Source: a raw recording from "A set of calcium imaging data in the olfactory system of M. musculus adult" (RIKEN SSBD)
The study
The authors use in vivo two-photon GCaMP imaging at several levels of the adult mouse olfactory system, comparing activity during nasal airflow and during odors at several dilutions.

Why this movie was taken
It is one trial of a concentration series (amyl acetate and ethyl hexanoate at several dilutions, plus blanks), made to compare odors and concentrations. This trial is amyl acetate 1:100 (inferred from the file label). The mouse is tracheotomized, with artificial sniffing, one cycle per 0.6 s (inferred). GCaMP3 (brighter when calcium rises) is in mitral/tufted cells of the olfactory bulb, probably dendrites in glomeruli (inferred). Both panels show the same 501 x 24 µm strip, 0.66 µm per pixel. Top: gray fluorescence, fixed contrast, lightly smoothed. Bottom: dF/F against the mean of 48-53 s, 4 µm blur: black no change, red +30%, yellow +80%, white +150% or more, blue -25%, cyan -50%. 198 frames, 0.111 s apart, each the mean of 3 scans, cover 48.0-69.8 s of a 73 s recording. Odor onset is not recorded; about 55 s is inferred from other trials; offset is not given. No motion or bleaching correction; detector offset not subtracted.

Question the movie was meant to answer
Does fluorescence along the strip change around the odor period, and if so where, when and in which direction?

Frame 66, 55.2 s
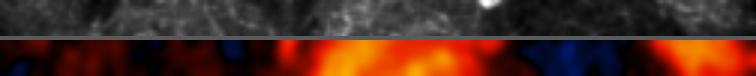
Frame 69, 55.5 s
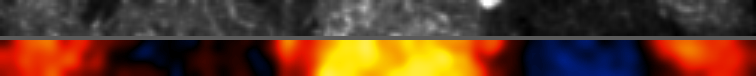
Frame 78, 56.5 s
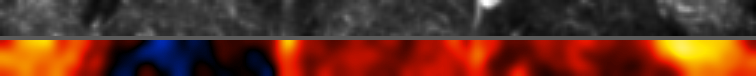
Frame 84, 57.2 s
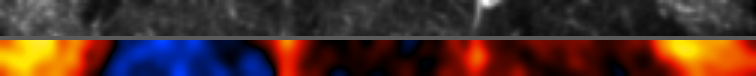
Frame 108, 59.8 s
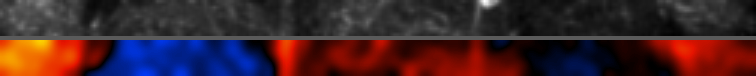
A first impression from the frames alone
Sniff rhythm and mean calcium are lost and regained at different times. Notes and frames: the tuft loses its rhythm of about 11% amplitude from 55.2 s, within the first odor sniff, yet its mean stays near baseline until about 56.8 s. It sinks to about 23% low only later. Near 61.5 s a clear sniff swing returns while the mean is still low. If only phasic input had been removed, the signal should settle within a few tenths of a second. Inference: early weak odor excitation or a steady drive fills the troughs, followed by loss of tonic sensory firing or by slower inhibition; at least two processes may set this suppression.

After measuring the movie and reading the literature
Sniff rhythm fades before the calcium level drops
In one smell-processing unit of one mouse brain, amyl acetate nearly erased the normal sniff-by-sniff rhythm about two seconds before the overall calcium level fell, in 2 of 2 amyl acetate trials but 0 of 2 ethyl hexanoate trials, probably because a brief odor excitation came first and a slower suppression followed.

What cannot be tested comes first: there is one trial per condition in one tuft of one mouse, no repeats, and no sensory-terminal, glutamate or inhibition-block data. The cause of the suppression stays open, and the likely source paper could not be read.

The order of events is real in 2 of 4 odor trials, both amyl acetate. Before odor, this large glomerular tuft follows each artificial sniff, swinging about 18% either side of its mean. With amyl acetate 1:100, the first odor sniff swings 0.06 peak to peak instead of 0.35-0.40, yet its mean is +0.03. The mean reaches about -0.30 only by 58 s. Half-loss times are 55.2 s for rhythm and 57.1 s for mean, whatever the window; half-recovery times are 61.7 and 68.3 s. A weak rhythm, 0.052, persists during suppression.

Something must hold the signal up early. Within a sniff it can fall almost seven times faster than its later descent, so stopped input should have brought it to -0.38 or lower by 55.75 s; it was +0.02. The weaker dilution, 1:2700, shows overt early excitation, +33%, with sniff steps about half a cycle from the airflow rhythm, well beyond what smooth drive would produce by chance. I infer a smaller early excitation at 1:100. Whether it cancels the rhythm or merely fills in as the rhythm fades is not settled: its remaining 0.034 rhythm is within the smooth-drive simulation.

The blank keeps rhythm and phase but rises about 0.1, so the air switch may feed the plateau. Neighbor light may lift it too: assuming 10% leakage, the early mean would be -0.07, though the order survives. Lateral motion is negligible at onset; focus is untested.

Against a general rule, ethyl hexanoate 1:2700 suppresses this tuft with rhythm and mean falling together, and 1:300 takes another course with deep suppression after odor. At similar low means the rhythm ranges from 0.05 to 0.115, so one shared variable does not set both. That supports "at least two processes" without naming them.

Biphasic responses, sniff-phase shifts and weaker responses at higher dose are known; PMC8059884 is nearest. What is left is the measured order in this tuft, and a post-odor phase advance of about 84 ms, decaying over about 6 s in 2 of 2 amyl acetate trials but brief or reversed with ethyl hexanoate.

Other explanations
1. Smooth or tonic odor drive fills the troughs as phasic input is lost (the reader's version): not excluded at 1:100; rejected as the whole story at 1:2700, where early rhythm is 0.108 against at most 0.034 simulated. About 35%.
2. Only phasic input removed, or slow GCaMP3 decay alone: rejected by the coasting test. Under 5%.
3. Air-switch shift: the blank raises the tuft mean about 0.1 from about 55.7 to 61.5 s with amplitude 0.18-0.20 and phase within 6 ms. It cannot remove rhythm, but may supply several percent of the plateau. About 5% as sole cause.
4. Light from bright neighbors: right third +0.09, left +0.02 early, so some gradient. Late neighbor rise of +0.96 moved the left third by +0.01. Subtracting 2-10% keeps the early rhythm loss and the late mean fall, but lowers the plateau to between +0.02 and -0.07. About 5%.
5. Motion or focus: no lateral shift at onset; z untested. About 5%.

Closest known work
Nearest opened: PMC8059884 (passages). M/T-dendrite glutamate and calcium show excitatory, adapting, suppressive and biphasic responses over sniffs (glutamate: 3.5% biphasic, 7.2% purely suppressive), and breathing-coupled or tonic responses by odor. Suppressive calcium nearly always comes with glutamate suppression. Left as new: only the measured order of rhythm loss and mean loss in one tuft, in the passages read.
- PMC12236928 (passages): short excitable window then prolonged odor-evoked inhibition. Within one sniff, not seconds.
- PMC11908152 (passages): nearly half of M/T glomeruli respond less above some dose. No sniff-rhythm timing in passages read.
- PMC7378796 (passages): sniff locking without odor, mitral phase advance with odor. Not the rhythm/mean order.
- PMC6597857 (passages): odor-evoked inhalation-linked suppression rare at 0.25 Hz.
- PMC5890244, PMC3610170 (passages): diverse M/T dynamics; nothing closer.
- Iwata et al. 2017: not opened.

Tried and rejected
- Repeated or saturated frames, lateral motion at onset: rejected.
- Air-switch alone: blank keeps the rhythm.
- Neighbor light as sole cause: rejected, though it may lift the plateau.
- Indicator decay alone: too fast to give the plateau.
- Rhythm always lost first in this tuft: rejected, ethyl hexanoate 1:2700 loses both together.
- Amplitude simply following mean: rejected. At means of -0.26 to -0.29, amplitude is 0.052 during AA 1:100, 0.102 during ethyl hexanoate 1:2700, 0.115 just after AA 1:100.
- Claim that cancellation is shown at 1:100: withdrawn after the simulation.
- A check was a failed script, rerun as a check.

